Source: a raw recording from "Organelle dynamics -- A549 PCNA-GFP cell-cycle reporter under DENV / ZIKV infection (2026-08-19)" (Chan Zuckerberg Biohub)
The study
The collection films live A549 human lung adenocarcinoma cells, endogenously tagged with PCNA-GFP, uninfected or infected with dengue or Zika virus at MOI 5 (70,000 cells seeded per well; 25 fields per condition, one well each), on a light-sheet and label-free microscope.

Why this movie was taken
It is one of 25 fields of the dengue well (B3), not selected for what it shows. Left: PCNA-GFP fluorescence in white, a reporter of DNA replication foci and so of S phase. Right: label-free phase of the same field, one plane. No channel reports which cells are infected. There are 67 frames, 30 min apart, from 5 h to 38 h after infection, so virus was added before filming; 0.227 µm per pixel. The fluorescence is a projection that may not span the cells' whole depth, reduced in size and shown with gamma 0.55 and fixed contrast; the brightest parts can saturate. Bleaching, drift and focus are uncorrected. Fields of one well may overlap, so they are not independent replicates. Uninfected (B2) and Zika (B4) movies share the layout.

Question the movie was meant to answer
Over this period after dengue virus exposure, do the PCNA signal and the cells' number, shape and division change, and if so when and in which cells?

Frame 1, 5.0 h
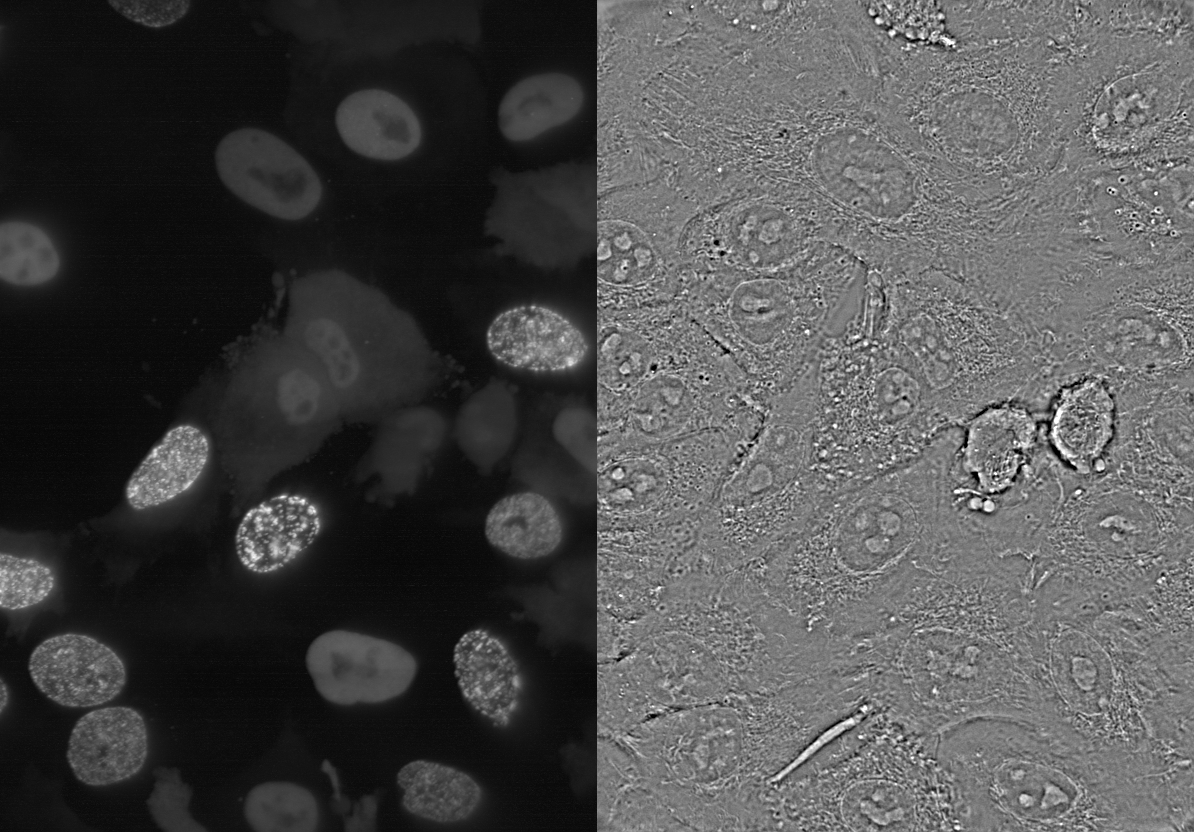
These A549 lung carcinoma cells form a nearly confluent, asynchronously cycling layer in which the PCNA-GFP pattern reports each cell's stage. PCNA is the sliding clamp that tethers DNA polymerase to its template. It is diffuse in the nucleus in G1 and G2, gathers into foci at replication sites during S phase, and normally spreads through the cell in mitosis.

Dengue is an RNA virus that replicates on ER membranes in the cytoplasm, so any effect on PCNA would probably be indirect, through cell-cycle control, stress or death. At 5 h, infected cells would be expected to be early in viral RNA and protein production, but nothing here identifies them.

Replication is active: about ten nuclei carry foci, from fine and dispersed (probably early S) to large clusters with a peripheral rim (probably mid to late S; in other cells replication reaches the nuclear periphery last [PMC3447815]). Others have smooth PCNA that spares the nucleoli, so they are in G1 or G2. Several nuclei visible in phase have almost no PCNA, perhaps because those cells are quiescent or poorly tagged. Most cells are flat, with intact nuclei and nucleoli. Two adjacent rounded, dense cells with weak, diffuse signal could be dividing, detaching or dying; later frames may separate these. This is the baseline, with no widespread damage.

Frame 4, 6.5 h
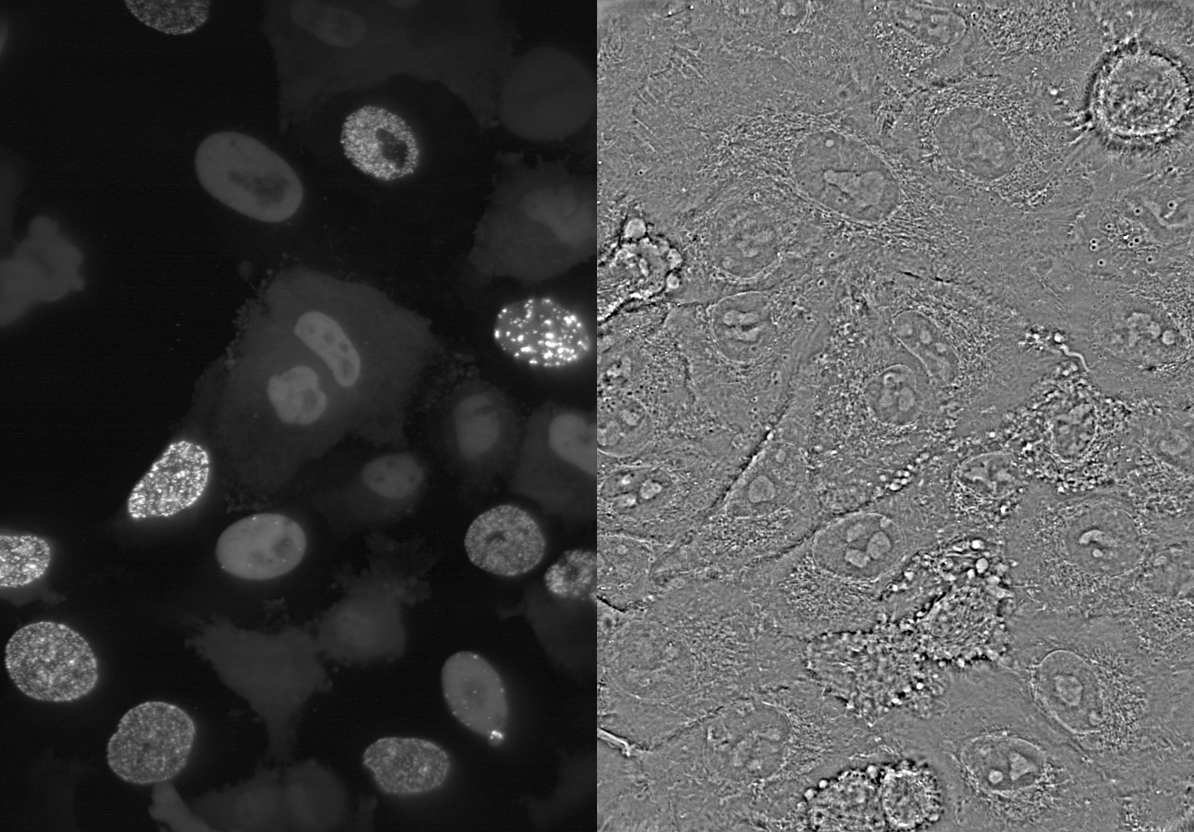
The layer is cycling briskly, with cells crossing every major transition within 90 minutes. Near the centre, a cell with smooth nuclear PCNA, evidently in G2, lost its nuclear boundary by 5.5 h, so the clamp flooded the cytoplasm. It rounded by 6.0 h and was two spreading, blebbing daughters by 6.5 h. A cell at the lower edge apparently divided too, the upper-right cell has just rounded, and one at the left edge has released its PCNA and is blebbing, probably in mitosis.

The two dense cells in my first note were newly divided sisters, not dying: they flattened and rebuilt nuclei that are regaining faint PCNA.

Replication also progresses. One smooth nucleus filled with foci within 30 minutes, marking S-phase entry, while two others lost theirs, leaving a few last dots, as clamps unload and the cells pass into G2. Another's foci have merged into fewer, brighter clusters, typical of late-replicating heterochromatin. Nothing here suggests arrest or death by 6.5 h, though infected cells cannot be identified.

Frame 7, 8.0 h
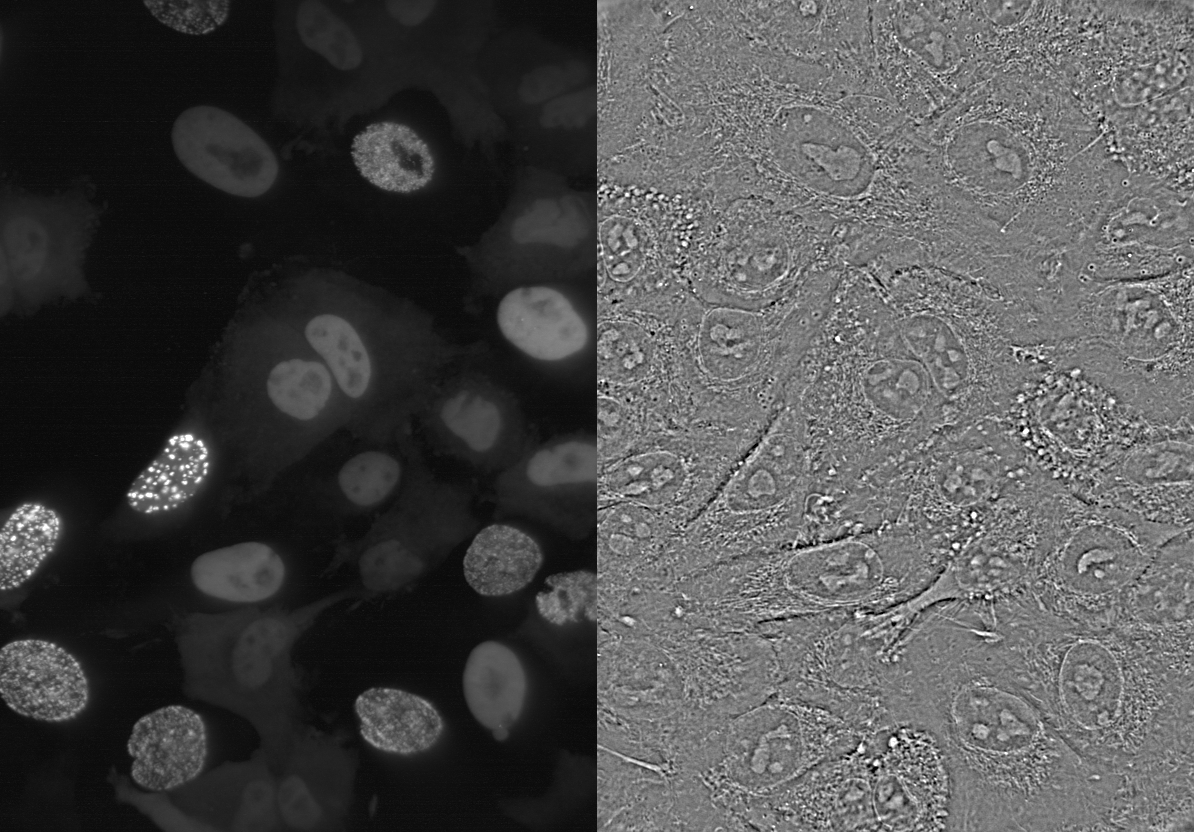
Mitosis is giving way to G1 while other cells finish S phase. The pair that divided near the centre have flattened and are rebuilding nuclei. Nucleoli are visible and PCNA is slowly returning by import through the new envelopes, though much remains cytoplasmic; a thin process, perhaps a remnant bridge, still runs between them. The rounded upper-right cell became two blebbing lobes by 7.0 h and has since spread, with two faint nuclei. The blebbing left-edge cell also flattened and rebuilt a nucleus, so it was leaving mitosis rather than dying.

At the right edge, a nucleus with bright late-S clusters lost nearly all of them by 7.0 h and was smooth by 7.5 h: replication ended, its clamps unloaded and it entered G2. Two nuclei with last dots also cleared. Left of centre, another nucleus's foci sharpened into fewer clusters against a darkening nucleoplasm, probably late-replicating heterochromatin. Finely speckled nuclei changed little, as expected in the longer earlier S phase. No arrest or death is evident.

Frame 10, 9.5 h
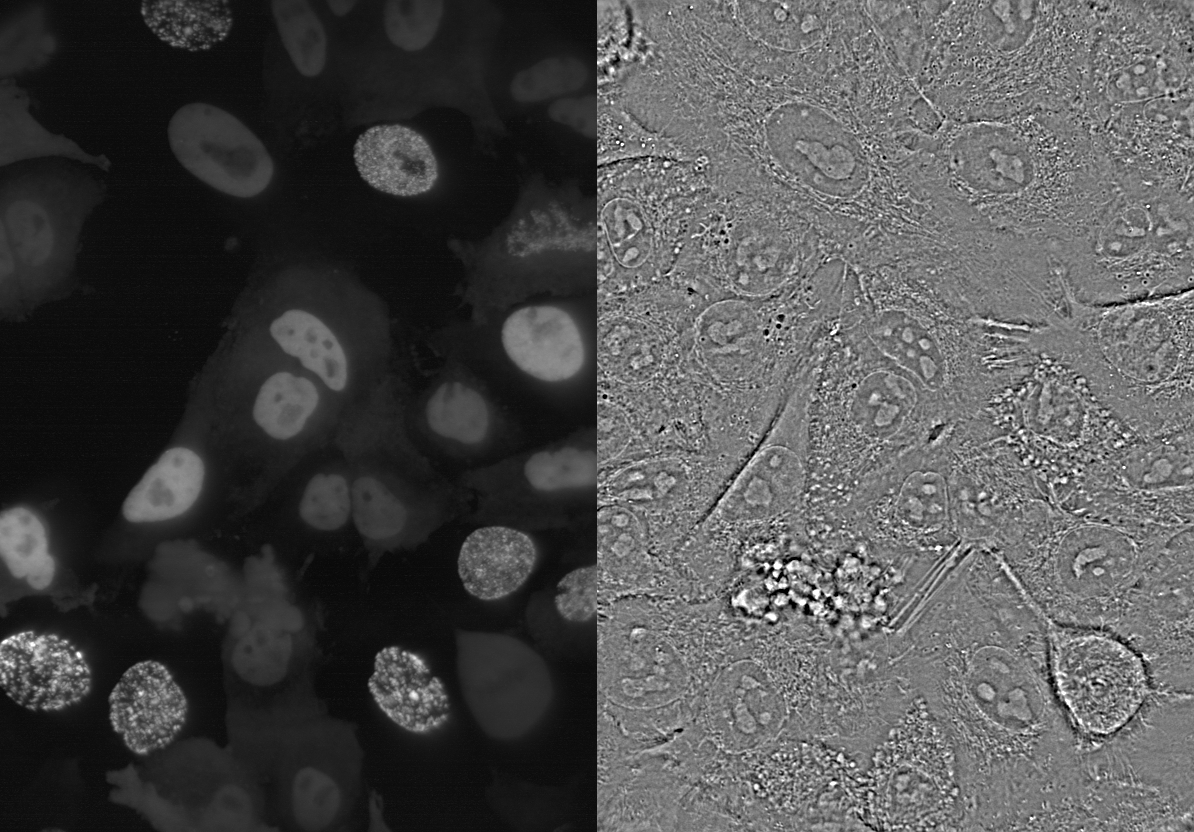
Cells keep completing S phase and entering mitosis. Below centre, a cell with smooth nuclear PCNA began retracting at 8.5 h and by 9.0 h was a sphere filled with PCNA, its nuclear envelope broken down. By 9.5 h it is two blebbing lobes, probably cytokinesis, since earlier divisions blebbed similarly and the cells then flattened; death is not yet excluded. At the lower right, another smooth-nucleus cell released its PCNA between 9.0 and 9.5 h and is rounding on retraction fibres as it enters mitosis.

The late-S nucleus left of centre lost nearly all its bright clusters within 30 minutes, and its last dots by 9.5 h. The left-edge nucleus thinned its foci more gradually, then cleared too: both are now in G2. Lower-field nuclei have coarser foci, consistent with mid-S progression.

The process that may have joined the earlier daughters is gone, suggesting separation. A granular, irregular PCNA patch at the upper right, present since 9.0 h, is unexplained. No arrest is evident.

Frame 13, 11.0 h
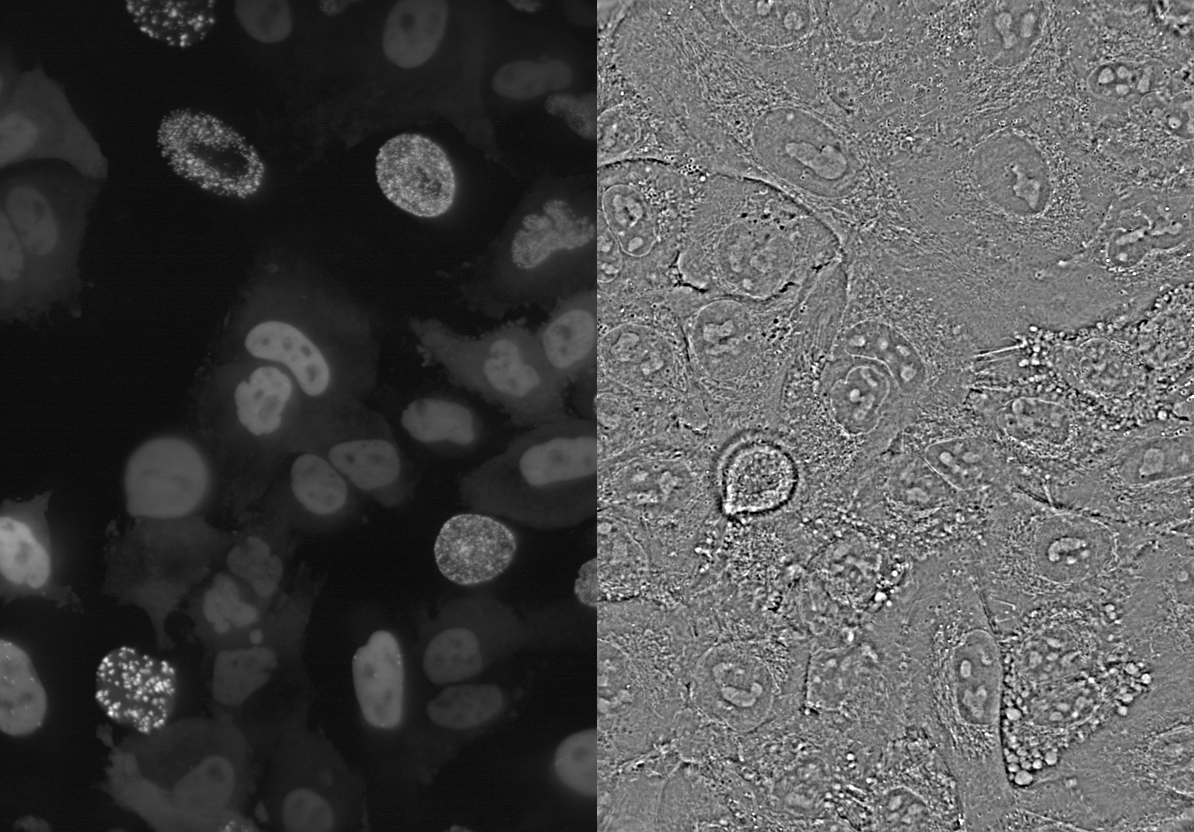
The layer still cycles vigorously: two mitoses finish and another begins. The lower-right cell was two lobes by 10.0 h and two flattened daughters with nuclei reimporting PCNA by 11.0 h. At the right, a bright, smooth nucleus broke down by 10.0 h; a faint dark band across the rounded cell is probably the metaphase plate excluding PCNA. It divided by 10.5 h and its daughters are respreading. Left of centre, the cell that apparently finished S phase by 9.5 h is now round and PCNA-filled, implying a short G2.

The upper-left nucleus gained foci from 10.5 h, entering S phase. The lower-centre nucleus unloaded its coarse late-S clusters between 10.0 and 10.5 h.

The blebbing lobes below centre respread, arguing against death, but one part holds two lobulated PCNA masses and a small separate body, while the other shows no clear nucleus. Missegregation or failed cytokinesis is possible. The upper-right granular patch now looks like a lobulated nucleus. Neither abnormality can be tied to dengue, and no general arrest appears.

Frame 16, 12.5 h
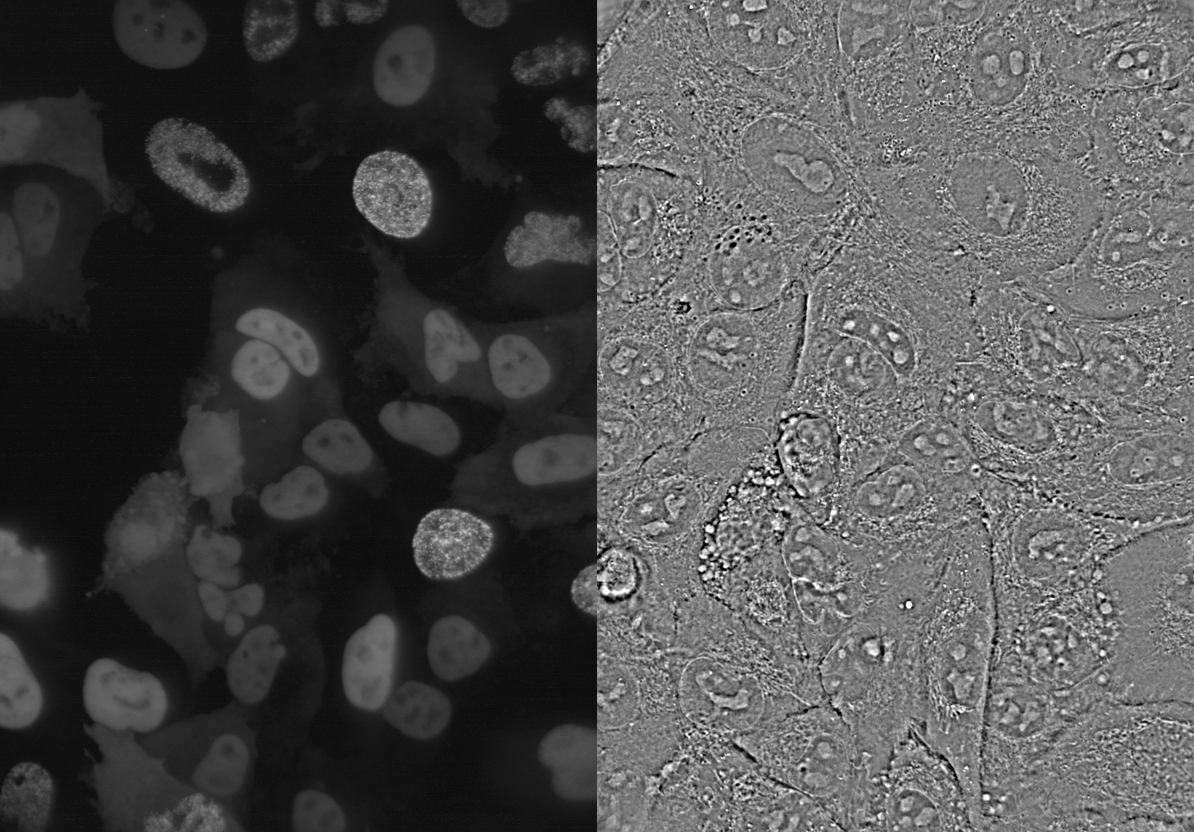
Both ends of S phase are in motion, and mitosis continues. The cell left of centre, round at 11.0 h, split into two lobes by 11.5 h, within an hour of still having an intact nucleus at 10.5 h, and its blebbing daughters are now respreading with PCNA still throughout the cell. A left-edge cell was a PCNA-filled sphere by 12.0 h and is now irregular, perhaps starting to divide.

The upper and lower-left nuclei with coarse late-S clusters lost nearly all of them within 30 minutes, entering G2 as clamps unloaded. Two smooth nuclei near the top gained foci by 12.0 h, entering S phase. The finely speckled nuclei changed little. The lobulated upper-right nucleus keeps fine foci, so it is probably replicating despite its shape.

Below centre, the abnormal division has left a cluster of unequal nuclear bodies, strengthening missegregation or failed cytokinesis. The cells stay flat, which argues against apoptosis. A dengue link remains untestable here, and no general arrest appears.

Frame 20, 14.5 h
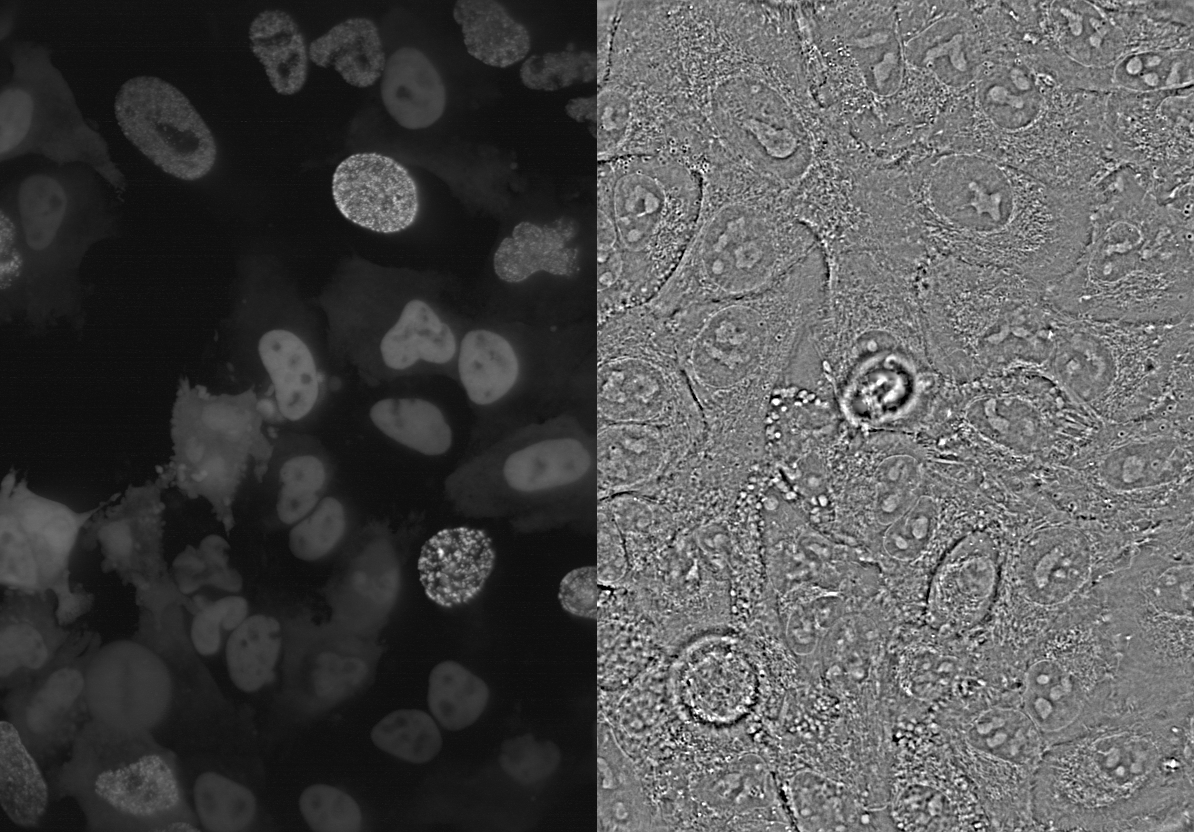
Most of the layer still divides normally, but one cell now appears to be dying. Near the centre, a smooth nucleus beside a crescent-shaped one became irregular at 13.0 h and broke into small rounded PCNA-containing bodies by 13.5 h, while phase showed violent blebbing and then a dense, refractile remnant. That sequence, without respreading, fits apoptosis. The crescent nucleus stays smooth and intact, so it probably belongs to a neighbour. A single death cannot be assigned to dengue.

Below centre, a cell retracted and released its PCNA by 13.5 h, cleaved by 14.0 h and is respreading as two daughters. The kidney-shaped lower-left nucleus then broke down; its cell is a sphere at 14.5 h, with a faint dark band suggesting a metaphase plate.

At centre right, fine foci have become fewer, sharper clusters as replication advances. The daughters left of centre still blebbed at their edges and kept PCNA in the cytoplasm three hours after cleavage, slower than earlier pairs. The unequal nuclear bodies persist.

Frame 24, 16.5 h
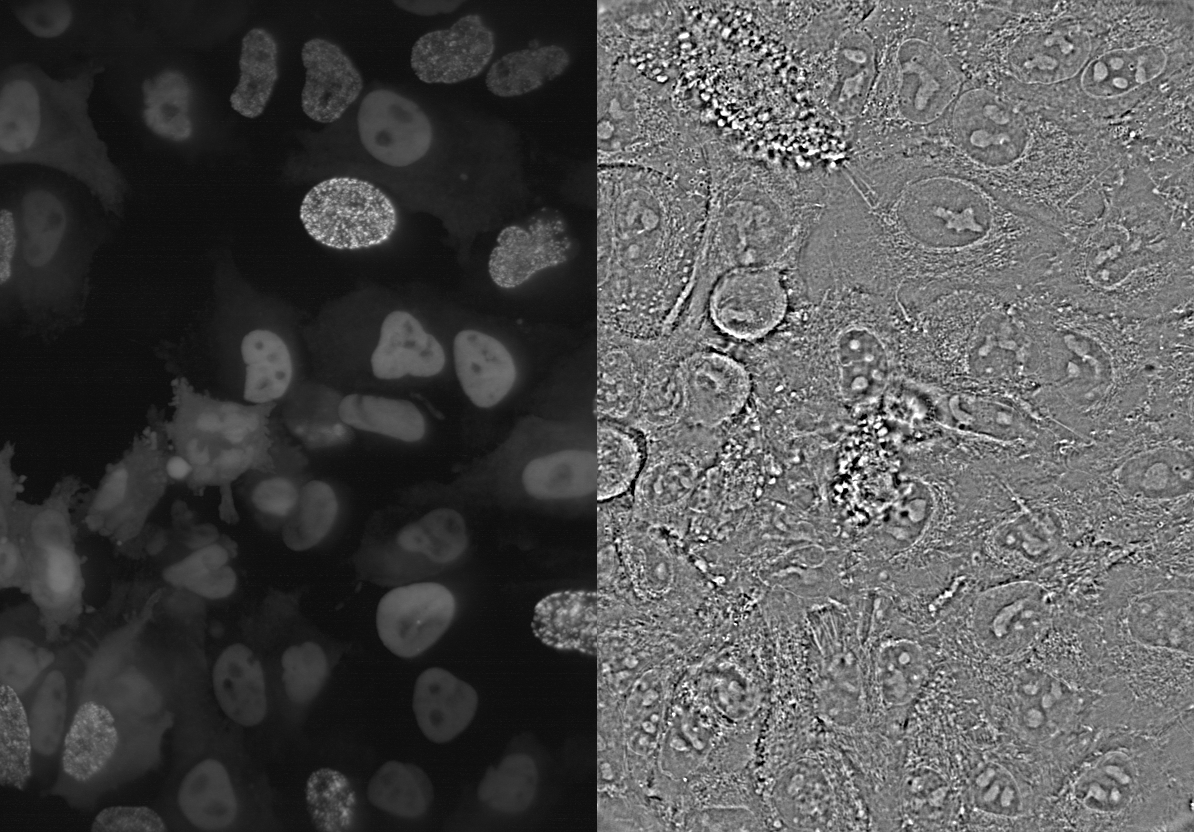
Cell death is spreading beyond a single cell while the rest still cycle. Two more cells collapse between 16.0 and 16.5 h. At the upper left, a nucleus that still carried fine foci shrinks into an irregular body as its cell becomes a granular, blebbing mass in phase. Near the centre, one of two adjoining nuclei condenses into a small, brighter body under similar blebbing. Apoptosis is likely, though 30 minutes is too little to prove it. In the first cell, collapse apparently struck during S phase. Dengue or replication stress could contribute, but neither is tested here.

Left of centre, several PCNA-poor cells have retracted and rounded. Their nuclei remain visible in phase, so they are not in metaphase; early mitosis, stress or detachment remain possible.

Elsewhere, the coarse late-S nucleus at centre right brightened its last clusters until 15.5 h, lost nearly all by 16.0 h and is now smooth, in G2. The lower-left sphere left mitosis and respread, and the daughters cleaved at 14.0 h have regained nuclear PCNA. The ragged earlier daughters still retain cytoplasmic PCNA five hours after cleavage.

